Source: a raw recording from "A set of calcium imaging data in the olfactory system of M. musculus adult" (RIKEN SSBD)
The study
Two-photon GCaMP imaging at several stages of the olfactory system of living adult mice, comparing activity during nasal airflow (natural breathing, artificial sniffing or continuous flow) and during odors at several dilutions.

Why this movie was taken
It is one recording of many, not picked for what it shows. A tracheotomized mouse, olfactory bulb, mitral/tufted cells expressing GCaMP3 (brighter when calcium rises); that these are dendrites in glomeruli is inferred. Odor: guaiacol 1:1000 (from the file label) for 12 s. Onset near 55 s is an estimate, not recorded, so the odor would end near 67 s. Artificial sniffing, about one cycle per 0.6 s (inferred). Both panels show the same 425 x 24 µm strip: top, fluorescence (gray); bottom, dF/F against the mean of 48-53 s (black no change; red, yellow, white increasing rises; blue, cyan falls). Frames are 0.101 s apart, each the mean of 3 scans, covering 48.0-75.8 s of an 81 s recording. Bottom panel blurred by 4 µm; no motion or bleaching correction, and detector offset not subtracted.

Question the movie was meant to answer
Does calcium in different parts of the strip change around the odor exposure, and if so where, when and in which direction, and is any change paced by the sniff cycle?

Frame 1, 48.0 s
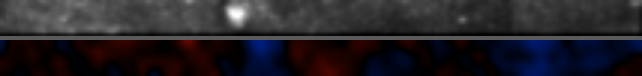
The strip most likely crosses several glomeruli of the olfactory bulb, where mitral and tufted cells spread their apical dendritic tufts. In the mouse, each glomerulus gathers axons from sensory neurons sharing one odorant receptor. Inhaled odor makes those axons release glutamate, the tufts depolarize, and calcium entering through voltage-gated channels and NMDA receptors brightens GCaMP3. Periglomerular and other interneurons can hold neighboring glomeruli down, so an odor may raise calcium in some and lower it in others. Because tracheotomy separates breathing from nasal airflow, artificial sniffs set when odor, and the mechanical push of air that some sensory neurons also detect, reaches the nose. Guaiacol will test which tufts respond, and whether they follow each sniff.

About 7 s before the estimated onset, the system is at rest, in clean air. GCaMP3 fills a diffuse, finely mottled neuropil, as intermingled dendrites would, with one bright compact body about 14 µm across, probably a juxtaglomerular tufted cell soma or an unusually GCaMP-rich cell. Calcium is near baseline, but two places sit about 5-7% low: a narrow site beside the bright body and a broad stretch of neuropil toward the far end. The tissue is not displaced in this frame, so a sideways shift is an unlikely cause; one frame cannot separate sniff-locked activity from noise.

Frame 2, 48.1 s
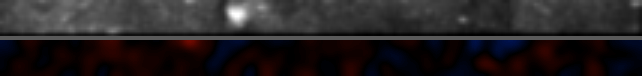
The mitral and tufted dendrites remain at rest in clean air, with no large calcium event, but the two sites that were low recover together in a tenth of a second. The site beside the bright cell body returns from about 7% below baseline to slightly above it, and the neuropil toward the far end does the same, while the rest of the strip barely changes. A weaker dip along the body's opposite flank is only a percent or two, no larger than noise.

Two separated sites changing in the same direction could mean that both receive a weak pulse of input as the artificial sniff draws air past their sensory axons. The tissue has not moved measurably, so a shift from pulse or breathing is a poor explanation. This interval covers only about a sixth of a sniff cycle, so it cannot yet show whether the resting dendrites follow the airflow.

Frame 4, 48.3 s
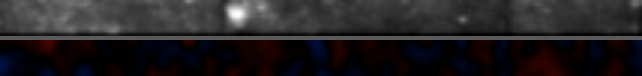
The mitral and tufted dendrites stay near resting calcium in clean air, with a small rise that peaks at 48.2 s and is partly gone by 48.3 s. The site beside the bright cell body, which contains a small bright spot that is perhaps a dendrite or part of another cell, rises about 5% above baseline and falls back to about 3%. The earlier dip there has gone, which argues against sustained inhibition.

The brighter neuropil near the far end, possibly a separate glomerulus, rises about 4% over much of its width at 48.2 s and also fades. Tufts sharing one glomerulus's sensory input could rise together when a sniff drives those axons, and the near and middle neuropil change by only about 1% over the same frames. The common timing at two sites favors weak shared input over noise, but only its return every 0.6 s or so would establish sniff-locking.

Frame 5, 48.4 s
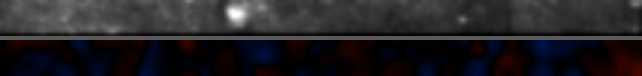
The mitral and tufted dendrites still rest near baseline calcium, and the small rise of 48.2 s has now run down. Both the site beside the bright cell body and the brighter neuropil toward the far end are about 2% below baseline, having declined together over two frames. Such a smooth, shared fall fits a weak input pulse ending and calcium and GCaMP3 relaxing over a few tenths of a second; photon noise would not be expected to carry two separated sites down together.

A faint rise at the extreme far end, near a bright spot at the edge that may be a dendrite or cell, is a few percent and about the size of the scatter there, so it is not evidence of a response. The bright cell body is steady. The record has covered about 0.4 s, less than one sniff cycle, so pacing by airflow remains untested.

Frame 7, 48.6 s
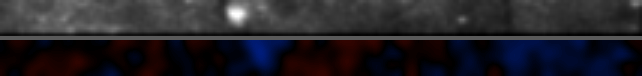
The mitral and tufted dendrites have completed about one sniff cycle in clean air, and two sites have traced the same small rise and fall. The site beside the bright cell body and the brighter neuropil toward the far end are both low at 48.5-48.6 s, by about 7% and 4-6%, as they were at 48.0 s, with their shared high in between at 48.2 s. The rest of the neuropil stays within a few percent of baseline; tissue just beyond the site beside the body is, if anything, faintly raised while that site is low.

The 0.6 s interval matches the inferred sniff, so sensory axons may release a little more glutamate with each pulse of airflow, leaving dendritic calcium lowest between sniffs. The tissue is displaced by no more than about 0.1 µm, far too little to produce changes of this size, so movement with pulse or breathing is unlikely. One repeat could still be chance, and more cycles are needed.

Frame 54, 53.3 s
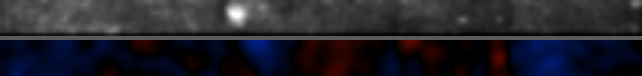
The mitral and tufted dendrites at two sites are clearly paced by the sniff even in clean air. Through 53.3 s, calcium at the site beside the bright cell body and in the broad patch toward the far end rises and falls about every 0.6 s, by roughly 6% and 4% either side of baseline. Both dip at 52.7 s, recover by 52.9-53.0 s, and are low again by 53.3 s. The large near-side neuropil has no such rhythm.

Movement does not explain this: tissue displacement at the sniff rate is below 0.1 µm, which would change these sites by a few tenths of a percent at most, and the small bright spot in the middle neuropil does not pulse. The rhythm also fills whole patches instead of forming a bright and a dark edge. Airflow is probably weakly driving sensory axons of these two sites. Mechanosensitive sensory neurons are one route, since some fire to moving fluid [PMC7198493]; traces of odor in the air are another. Why the near side lacks the rhythm is unknown, but different receptors could differ in sensitivity.

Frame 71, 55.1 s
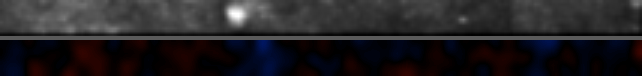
The mitral and tufted dendrites show no odor response yet, although the estimated guaiacol onset has just arrived. Even if the valve opened on time, odor must still be drawn in, transduced in the sensory neurons and relayed at the glomerulus, so a flat signal at 55.1 s says nothing about their tuning.

The clean-air rhythm persists. Calcium at the site beside the bright cell body is lowest near 54.5 s, about 7% down, rises to about 5% up at 54.8 s and is low again at 55.1 s, one sniff later. The far patch dips with it near 54.5 s, though its recovery is weaker in this cycle. A brief dark patch on the body's lower edge at 54.8 s does not signal movement of the soma, because no displacement accompanies it and the rhythm beside it has the same size and timing as in earlier cycles.

The near-side neuropil changes by only a few percent and shows no consistent sniff rhythm. Airflow-driven input therefore seems to reach some glomeruli and not others. Odor-evoked calcium should outgrow this rhythm.

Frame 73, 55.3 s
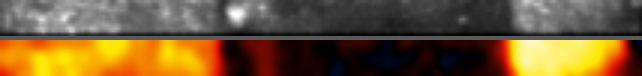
Guaiacol has evidently reached the nose, and two separate groups of mitral and tufted dendrites respond almost together. Between 55.1 and 55.2 s, calcium rises throughout the neuropil on the near side of the bright cell body and in a patch about 70 µm wide toward the far end. Both climb further by 55.3 s, the far patch more strongly. Earlier clean-air sniffs produced nothing comparable, and the cell body stays in place, so neither airflow alone nor movement explains this.

The sharp borders fit glomeruli: sensory axons sharing a guaiacol-sensitive receptor probably release glutamate onto all the tufts inside, depolarizing them and admitting calcium. The far patch is about the size of one mouse glomerulus; the near region, about 145 µm wide, could hold two.

The neuropil between them stays near baseline, so its inputs are probably insensitive to this dose, without clear inhibition yet. The bright soma does not clearly respond. The site beside it is still low at 55.2 s and about 12% up by 55.3 s, already above its clean-air peaks, so it may be starting a smaller, later response.

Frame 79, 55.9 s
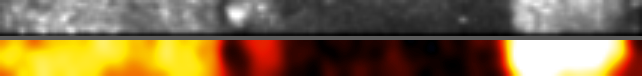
The responding dendrites are now driven sniff by sniff. In the near-side neuropil, calcium peaks around 55.4 s, falls until 55.7 s, turns up at 55.8 s and by 55.9 s exceeds its first peak. The two rises begin about 0.6 s apart, matching the inferred sniff. Each inhalation probably delivers a fresh pulse of guaiacol, and transmitter release wanes between pulses. The higher second peak fits a new rise added to leftover calcium, or odor still building up in the nose.

The far glomerulus climbs until about 55.7 s and then holds almost level while near-side calcium falls by half and returns. Its raw fluorescence, which is not clipped, shows no matching ripple, so its tufts probably receive drive that outlasts the interval between sniffs, though slow or nearly saturated indicator could also smooth it.

A third site, about 20 µm wide beside the bright soma, peaks near 55.5-55.6 s at about 27%, dips at 55.8 s and returns at 55.9 s, slightly behind the near side. This is the place that pulsed in clean air, now several times stronger. The soma and middle neuropil stay near baseline.

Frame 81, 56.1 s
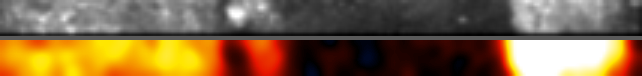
The near-side dendrites pass the peak of their second odor-driven sniff while the narrow site beside the bright soma is still rising. Near-side calcium is highest around 56.0 s, about 0.6 s after its first peak, and has begun to fall by 56.1 s, probably because sensory axons release less glutamate as the guaiacol pulse wanes. The site beside the soma strengthens through both frames, to about 35%.

This repeats the lag seen on the first sniff, and opposite trends in neighboring neuropil are hard to explain by light spreading from the near side. The soma holds its position and rises only faintly, about 10%, so movement does not explain it. The late site may belong to another glomerulus whose receptor binds guaiacol more weakly, so its axons take longer to drive the tufts, though slower local circuitry is possible.

The far glomerulus remains above the limit of the dF/F scale, but its raw fluorescence has stopped climbing and slips by a few percent at 56.1 s. Faint dips in the middle neuropil change place from frame to frame, so they do not show inhibition.

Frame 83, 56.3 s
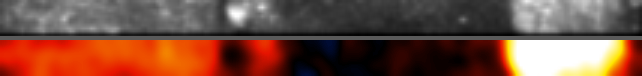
The near-side dendrites are in the falling phase of their second odor sniff. Their calcium drops steadily through 56.2 and 56.3 s yet stays well above baseline across the whole region. Glutamate release has probably waned as the guaiacol pulse passes, while slow GCaMP3 decay and residual calcium keep the signal from reaching rest before the next inhalation.

The narrow site beside the bright soma holds at 56.2 s and has lost about a quarter of its rise by 56.3 s, so its lag now covers the fall as well as the rise. The soma darkens toward baseline as both neighbors decline, so its faint earlier rise was probably their signal blurred or scattered onto it.

The far glomerulus is still beyond the dF/F scale, but it has passed its peak: raw fluorescence is about 8% below its 55.7 s maximum. Its decline is slow, without the near side's deep fall between sniffs, so its drive appears to be weakening gradually while guaiacol is still arriving. In the middle neuropil, a faint dip near the late site lasts all three frames. Local inhibition is possible, but it remains close to resting flicker.

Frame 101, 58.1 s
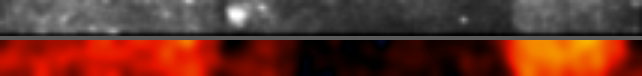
The far glomerulus is losing its odor response in steps paced by the sniff, while the near-side dendrites still follow each inhalation with a rise. Far-glomerulus calcium drops most steeply at about 56.4-56.5, 56.9-57.1 and 57.6-57.8 s, each time as the near side begins to rise, and nearly levels off as the near side falls. Every fresh pulse of guaiacol seems to remove drive instead of adding it. That fits highly activated sensory neurons being pushed further into depolarization block: strong odor can inactivate sodium channels in these cells [PMC6045664]. Interneurons excited by each sniff and suppressing glutamate release or the tufts could do the same, and adaptation may add to it; glutamate input to other mouse glomeruli adapts more at higher odor concentration [PMC8059884]. Bleaching is unlikely, since the near side still reaches strong peaks.

Near-side calcium jumps between 57.6 and 57.7 s, stays high at 57.8 s and falls over the next 0.3 s. The site beside the soma peaks at 57.8-57.9 s, so its roughly 0.1 s lag persists.

The soma stays near baseline, and the middle neuropil's shifting dips do not suggest sustained inhibition.

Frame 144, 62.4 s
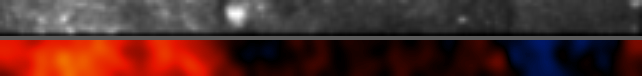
The far glomerulus has lost its response while the near-side dendrites still follow each sniff, so odor delivery has probably not stopped. Far-glomerulus calcium reached baseline around 60 s and is now at or slightly below it, about 6% down in the half nearer the soma. It has also lost the sniff rhythm it had in clean air, as though its tufts no longer receive even the weak airflow-driven input. Block or adaptation of its sensory neurons could end the drive; an undershoot suggests lost resting input, inhibition or afterhyperpolarization. Other trials of the same field repeat this silence and undershoot, which makes focus drift or local bleaching unlikely.

Near-side calcium peaks at 61.9 s, falls until 62.3 s and recovers by 62.4 s, keeping the 0.6 s rhythm. The portion closest to the soma runs slightly later than the rest, by about 0.02 s, which modestly supports two glomeruli with different timing.

The site beside the soma has lost most of its sustained rise but not its pulse: it still swings from about 11% up at 62.0 s to 3% down at 62.3 s, little different in size from its clean-air rhythm.

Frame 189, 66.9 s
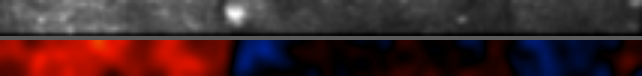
Late in the estimated odor period, the glomeruli have diverged: the near-side dendrites still follow each sniff, while both sites whose responses faded now sit below resting calcium. Near-side calcium bottoms at 66.4-66.5 s, jumps by 66.6 s, peaks at 66.7 s and then falls. Guaiacol is probably still arriving, and these tufts remain responsive after about 11 s.

The two low sites differ. The site beside the soma still pulses with the sniff, from about 9% to 2% below baseline, so some airflow- or odor-paced input survives on a lowered baseline. The far glomerulus is steadily low and has no measurable rhythm; its half nearer the soma rests 5-9% down, about where it sat between clean-air sniffs. Its sensory axons may have adapted or entered block and lost even their airflow-driven input; interneuron inhibition or afterhyperpolarization could contribute. In the site beside the soma, inhibition or partial adaptation is likelier than complete loss of input.

The middle neuropil stays near baseline, which argues against uniform bleaching. Other trials repeat the far undershoot; the shallow fall beside the soma is less consistent among them.

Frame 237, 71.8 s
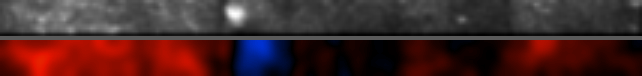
The glomeruli change over as guaiacol probably begins to clear. Near-side peaks fall from about 43% at 66.7 s to 23% by 67.9 s, stay weakest until about 69.2 s, and then grow to 37% by 71.6 s. The abrupt loss around 67.3-67.9 s fits the valve closing about when estimated, with residue still arriving on each sniff.

The far glomerulus regains its pulse about 2 s later. Small sniff-paced rises appear from 69.2 s, first in its half nearer the soma, and grow with each cycle to about 30% there at 71.5-71.6 s, in step with the near side. A lower concentration could let strongly driven sensory neurons recover from depolarization block or adaptation and fire on each inhalation; waning interneuron inhibition is another possibility. This recovery argues against local bleaching or steady focus drift in the far glomerulus.

The site beside the soma does the opposite: its pulse largely disappears after about 69 s as it settles 11-14% below baseline, lower than any clean-air trough average. The same fall recurs in other trials, so prolonged suppression or lost input is likelier than random drift. The middle neuropil stays near baseline.

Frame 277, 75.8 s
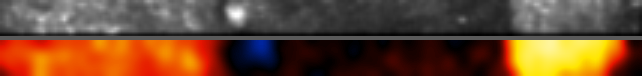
The far glomerulus has moved from near-baseline troughs to large calcium swings on every sniff, and now outresponds the near-side dendrites. Its peaks have grown almost cycle by cycle, from about 25% at 71.6 s to nearly 100%, while near-side peaks have leveled near 40%. Both bottom at 75.5 s, turn up at 75.6 s and are high by 75.7-75.8 s, about 0.6 s after their high at 75.1-75.2 s, so inhaled odor probably still drives both. Far-glomerulus troughs now stay well above baseline, as expected if a new pulse arrives before calcium and GCaMP3 have relaxed.

Its order of strong onset, silence and strong return, about 9 s after the estimated odor end, fits highly sensitive sensory neurons leaving depolarization block as guaiacol thins. Receding adaptation or interneuron inhibition could contribute, and the odor's true timing is unrecorded.

The site beside the soma remains below baseline, about 6-12% over this cycle, with a weak pulse. The soma has not moved enough to account for this and other trials show the same late fall, so suppression or lost input is likelier than drift, though a small focus change is not excluded. The middle neuropil stays quiet, so the recovery is glomerulus-specific. The record ends before either responding region returns to rest.

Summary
In each glomerulus, sensory axons excite mitral and tufted dendrites, whose calcium brightens GCaMP3. In clean air, a far glomerulus and a narrow site beside the bright soma already pulsed with each 0.6 s sniff, by about 4% and 6%; the near side did not. At 55.2 s calcium rose in the near-side neuropil, probably two glomeruli, and in the far glomerulus; the site beside the soma followed about 0.1 s later. Near-side calcium then peaked every 0.60 s to the end, largest at 56.0-56.6 s (about 85%), falling to about 43% by 66.7 s, weakest at 67.9-69.2 s (about 23%), then recovering to about 40%. The far glomerulus responded most strongly, peaked near 55.7 s, and fell in steps on each sniff to baseline around 60 s, then slightly below, without rhythm. Its pulse returned from 69.2 s and grew to nearly 100% by 75.7 s. Depolarization block of its sensory neurons, then relief as odor thinned, probably explains this. The site beside the soma faded below baseline and lost most of its pulse after 69 s, while the middle neuropil stayed near rest.

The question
Largely answered. Calcium rises from 55.2 s in the near-side neuropil and far glomerulus, more weakly and later beside the soma, and hardly in the middle neuropil. Pacing is clear in three places: near side from 55.2 s to the end; far glomerulus in clean air, during its stepwise fall (drops coincide with near-side rises), and again from 69.2 s; the site beside the soma in clean air and through most of the odor. Movement does not explain the clean-air rhythm: sniff-rate displacement was below 0.1 µm, and a bright spot in unresponsive tissue did not pulse. The far undershoot and the late fall beside the soma repeat in three other trials, so they are unlikely to be random drift, though a focus change cannot be fully excluded. Neither odor timing nor sniff phase was recorded; the near-side drop at 67.3-67.9 s fits odor ending near 67 s.

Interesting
1. The far glomerulus responds, falls silent and returns, in this and three other trials. Each odor sniff lowered its calcium during the fall, and recovery began about 2 s after near-side peaks dropped. This could mean highly sensitive receptor neurons enter depolarization block, known in strongly driven sensory neurons [PMC6045664], and recover as odor thins. I am confident of the sequence and moderately confident of block; adaptation or sniff-driven inhibition could contribute. Suppressed mitral/tufted calcium usually accompanies reduced glutamate input in other glomeruli [PMC8059884]. Weaker guaiacol should shorten the silence; imaging calcium and glutamate release in the axons would separate failed input from local inhibition.

2. Near-side sniff responses drop by about half at 67.3-67.9 s, then partly recover and persist to 75.8 s, a pattern repeated in other trials. Its cause is not shown. Odor removal with lingering residue could explain the drop; relief from adaptation or circuit rebound could explain the recovery. A photoionization detector at the nose, with blank-air trials, would test this.

3. Clean air drives the far glomerulus and the site beside the soma, not the near side. Mechanosensitive sensory neurons or trace odor could be responsible; varying airflow with filtered air would separate them. The site beside the soma lags the near side and ends suppressed. I am confident of the rhythm and lag, fairly confident of the late fall, and unsure of its cause; a calcium-insensitive reference dye would expose any focus drift, and blocking GABA receptors would test inhibition.

